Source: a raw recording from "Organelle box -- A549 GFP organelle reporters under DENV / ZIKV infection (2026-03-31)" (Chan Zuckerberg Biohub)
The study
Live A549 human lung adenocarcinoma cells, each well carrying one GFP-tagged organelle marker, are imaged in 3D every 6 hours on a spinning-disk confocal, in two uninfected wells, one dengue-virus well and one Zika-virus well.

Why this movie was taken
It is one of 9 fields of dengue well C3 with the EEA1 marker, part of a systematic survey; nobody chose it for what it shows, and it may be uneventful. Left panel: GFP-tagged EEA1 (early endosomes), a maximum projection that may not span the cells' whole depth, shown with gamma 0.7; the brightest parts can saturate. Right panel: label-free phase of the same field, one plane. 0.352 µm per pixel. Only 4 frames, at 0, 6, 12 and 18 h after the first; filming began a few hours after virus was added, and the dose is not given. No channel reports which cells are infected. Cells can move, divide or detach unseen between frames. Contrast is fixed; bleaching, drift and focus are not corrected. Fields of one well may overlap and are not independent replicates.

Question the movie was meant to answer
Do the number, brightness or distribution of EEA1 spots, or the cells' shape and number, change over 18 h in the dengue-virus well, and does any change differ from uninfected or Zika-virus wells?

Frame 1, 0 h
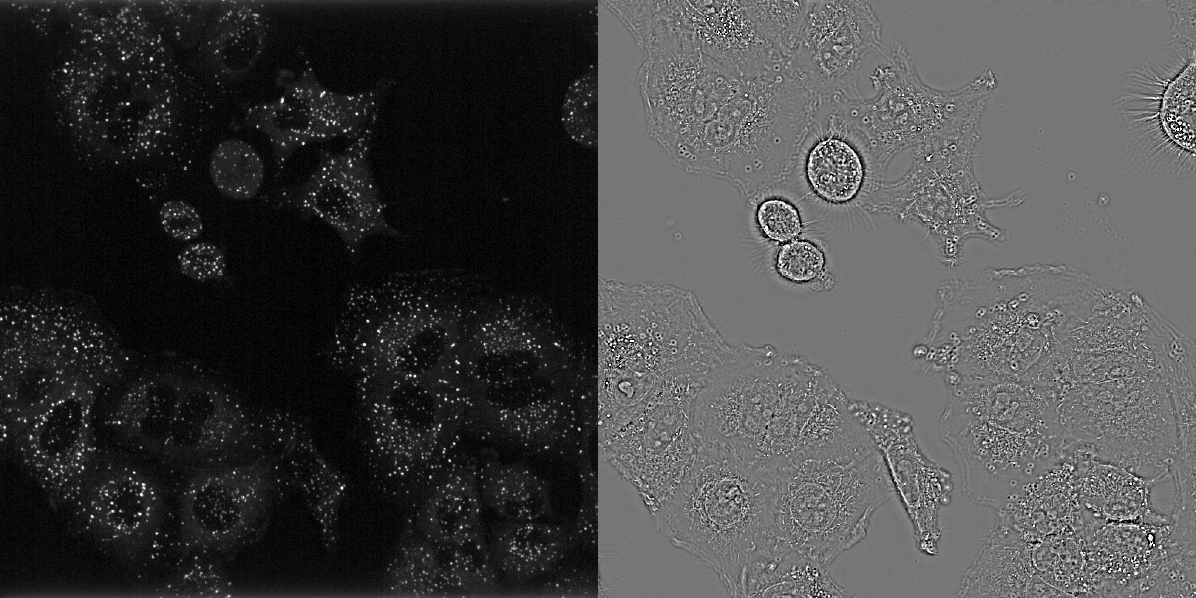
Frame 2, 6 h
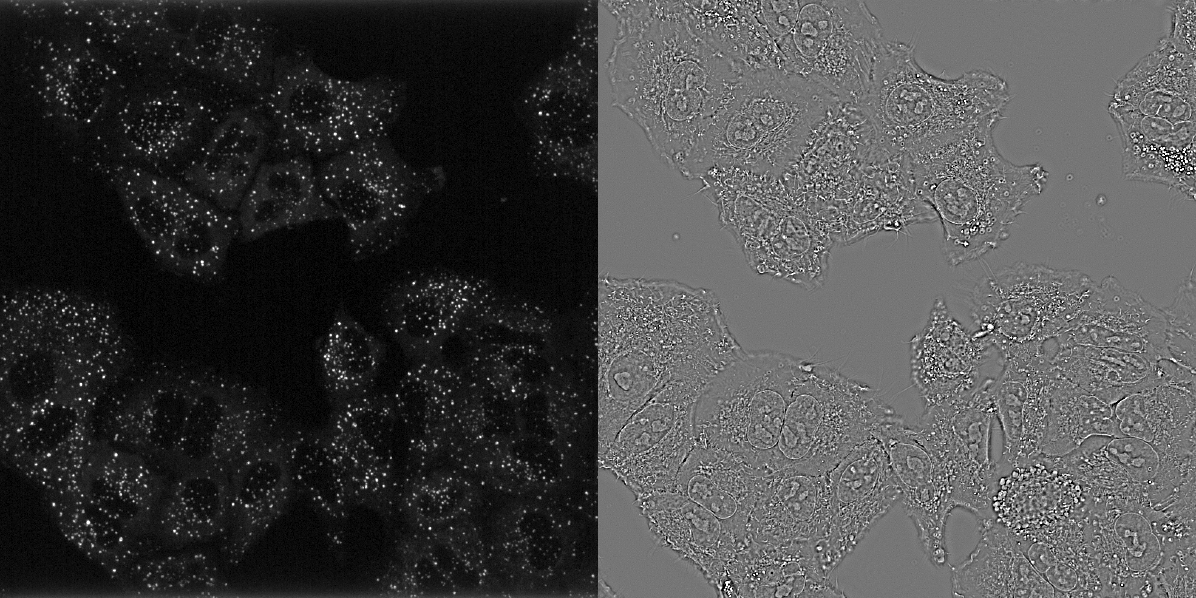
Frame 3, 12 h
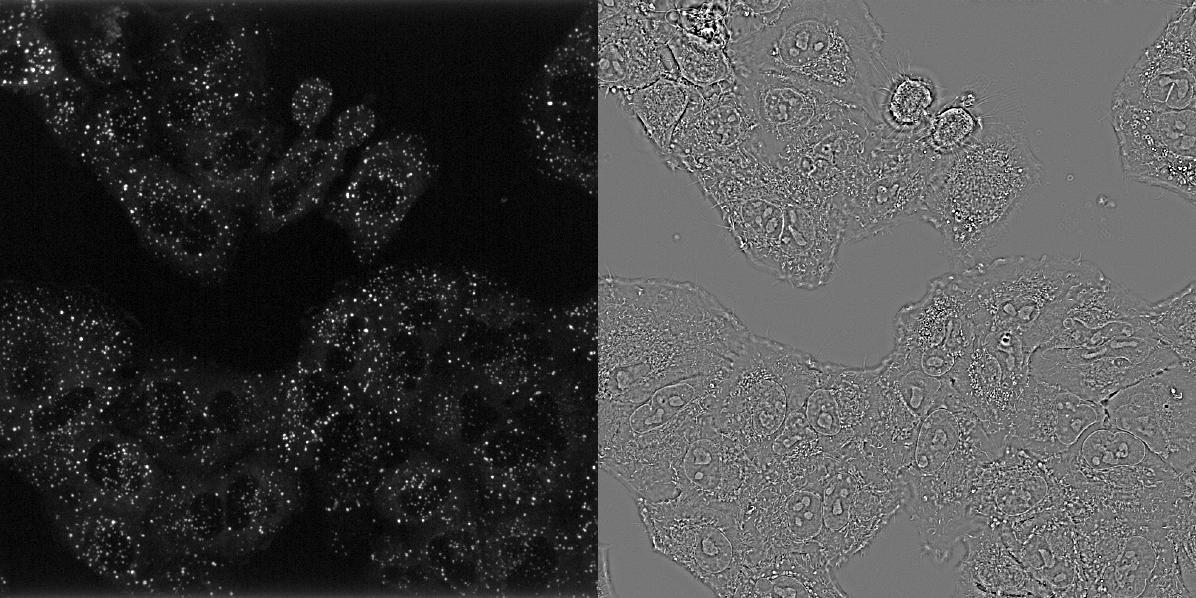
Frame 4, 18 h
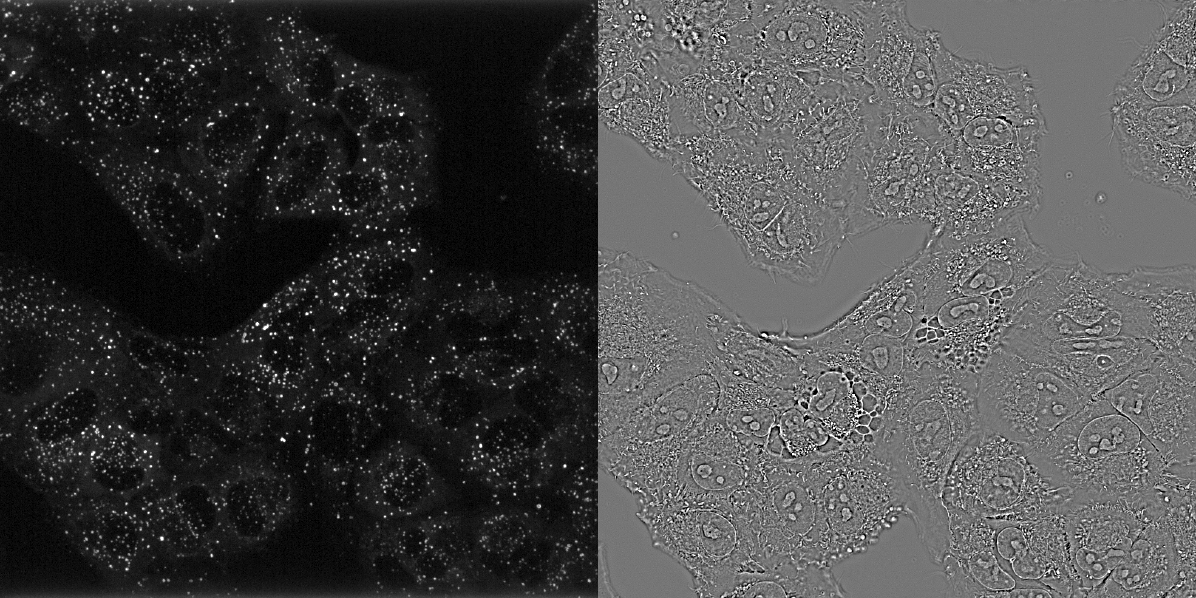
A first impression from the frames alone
Rapid honeycomb vacuolation without EEA1-outlined rims in a few attached cells. Seen: these regions are ordinary at 12 h, but at 18 h clear, phase-bounded compartments are packed beside and around nuclei, while the cells remain spread in the sheet. EEA1 stays in small spots and does not trace the compartments. Established: vacuoles swollen by PIKfyve loss often carry late endosomal or lysosomal membrane, macropinosomes lose early markers as they mature, and ER-derived vacuoles occur in Zika infection. Inference: the compartments lie beyond the EEA1 stage or outside the endocytic route. In dengue-exposed cells this could be a rare late infection state, paraptosis-like stress or spontaneous vacuolation. Infection status is unknown, and EEA1 could be lost from swollen early endosomes.

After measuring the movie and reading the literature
Two foam-like patches in dengue-well cells
In 1 of 6 fields examined, two small patches of attached lung cells in a dengue-virus well contained clusters of clear, foam-like compartments about 2–5 µm wide at 18 hours that were not there at 12 hours and showed no bright early-endosome rim; what the compartments are, and whether the virus had any part in them, is untested.

What remains untested comes first: the membrane identity of the compartments, whether they are inside cells, whether these cells are infected, and what becomes of them. No marker, z-stack or later frame is available here.

What is seen: in 1 of 6 fields, and in its last frame only, two patches of the lower cell sheet contain packed, clear compartments with bright walls, like foam. I marked 26 by hand, about 2–5 µm wide. The clusters are absent at 0, 6 and 12 h, although one bright-walled body with two dark centres is already present near the future upper patch at 12 h. Surrounding nuclei are sharp in both frames, so a general focus shift is not the cause.

The EEA1 statement holds in a limited form. GFP is lower inside than at the wall in 12 of 12 lower compartments and 10 of 14 upper ones; the upper result is weak, with four against. The walls are no brighter than surrounding cytoplasm, and a continuous artificial rim of about 4% of a typical spot's brightness would have stood out. A patchy or thinner coat could be hidden by the reduced maximum projection. The projection cannot have made the honeycomb, which is in the separate single-plane phase image; a local reconstruction effect there is unlikely but not excluded.

My best guess is swollen intracellular vacuoles (about 65%). The graded, rounded compartments within granular cytoplasm of the upper patch favour this. The larger angular ones around a compact body in the lower patch may be fluid pockets between retracting cells; gaps crossed by fibres occur in other fields. Missing EEA1 does not separate late endosomes, macropinosomes, dilated ER or extracellular space, so the first reader's placement beyond the EEA1 stage is untested.

A dengue link is not supported. I saw no comparable cluster in 0 of 1 other dengue, 0 of 1 Zika and 0 of 3 uninfected fields, by eye and not blind. Two automatic detectors failed on the visible case and the third separated it only weakly. One positive field cannot show or rule out an association.

The record has no paper and searches found none. Vacuolation is known in dengue-exposed monocytes, the nearest paper I opened, in Zika infection and in drug-treated A549. What is left as new is one live example in dengue-well A549. The verdict: a real, local event of unknown cause. The SEC61B wells and the raw EEA1 stack would be the quickest checks, with an infection stain in a repeat.

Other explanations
1) Fluid pockets between cells, or a web of retraction threads around contracting cells: about 27% overall, higher for the lower patch. For: thick walls and angular pockets around a compact body; fibre-crossed gaps in DENV_2 and an uninfected field. Against: small rounded graded compartments inside granular cytoplasm of the upper patch. 2) Dengue-caused ER or paraptosis-like vacuolation: about 10%, counted inside the vacuole reading. For: ER-derived vacuolation is described in Zika and vacuolated monocytes after dengue exposure. Against: 1 of 2 dengue fields, 0 of 1 Zika field, no infection marker. 3) Spontaneous or stress vacuolation, including macropinosome or late-endosome swelling: about 55%, also inside the vacuole reading. For: local and rare; A549 can vacuolate by macropinocytosis under a drug. Against: 0 of 3 uninfected fields, too few to exclude. 4) Focus or phase-reconstruction artefact: about 5%. Against: sharp neighbours and lower GFP inside. 5) Lipid droplets: about 3%. Against: droplets should be bright here, these are mostly dark with bright walls (established knowledge).

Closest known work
Nearest opened: PMC8121593, dengue exposure raised vacuolated mononuclear cells in whole blood at 24 h (82.5% against 24.1% mock). Same: dengue, vacuoles, about a day. Differs: blood monocytes, fixed stain, TNF-linked. Left as new: only a live, two-patch example in dengue-well A549 without a visible EEA1 rim, infection unknown. PMC6971992 (review, opened): ER-derived vacuoles and paraptosis-like death in Zika, citing Monel 2017. PMC5470047 (Monel 2017): tried, not in the open collection, not read. PMC7508361 (opened) and PMC9555206 (opened): Zika vacuolation in myoblasts and neural progenitors; other virus and cells. PMC9267113 (opened): A549 vacuoles by macropinocytosis after Jaspine B at 4 h; same cell line, no virus. PMC4329815 (opened): macropinosome-derived vacuoles with LAMP1/Rab7; has markers and inducers. PMC3966871 (opened in part): dengue-2 A549 proteome at 28 h; the passages returned do not describe vacuolation. PMC4018392 (abstract only): TBEV-infected Caco-2 with cytoplasmic vacuolization and dilated rough ER.

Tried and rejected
Three automatic detectors. First: densest cluster in main frame 4, 7 within 30 px, against 5 in DENV_2 and ZIKV_0 at their highest; it flagged many ordinary granules, so the margin is weak. Second: 3 hits in main frame 4, also 3 in uninfected1_2, so no difference, and it missed most of the visible honeycomb. Third: 0 hits in main frame 4, 1 in uninfected1_6; it failed on the case I can see. Neither the second nor the third counts as evidence of absence. Absence elsewhere rests on eye only. Four of nine listed movies were not opened (limit of five). Fate is untestable (18 h is the last frame), and onset is known only to within 6 h. Raw-data limits: GFP is a reduced, gamma-adjusted maximum projection, which could hide a thin rim or overlay spots from other depths; it cannot create the phase honeycomb, which is one plane. That phase plane is a reconstruction, and a local effect cannot be fully excluded.

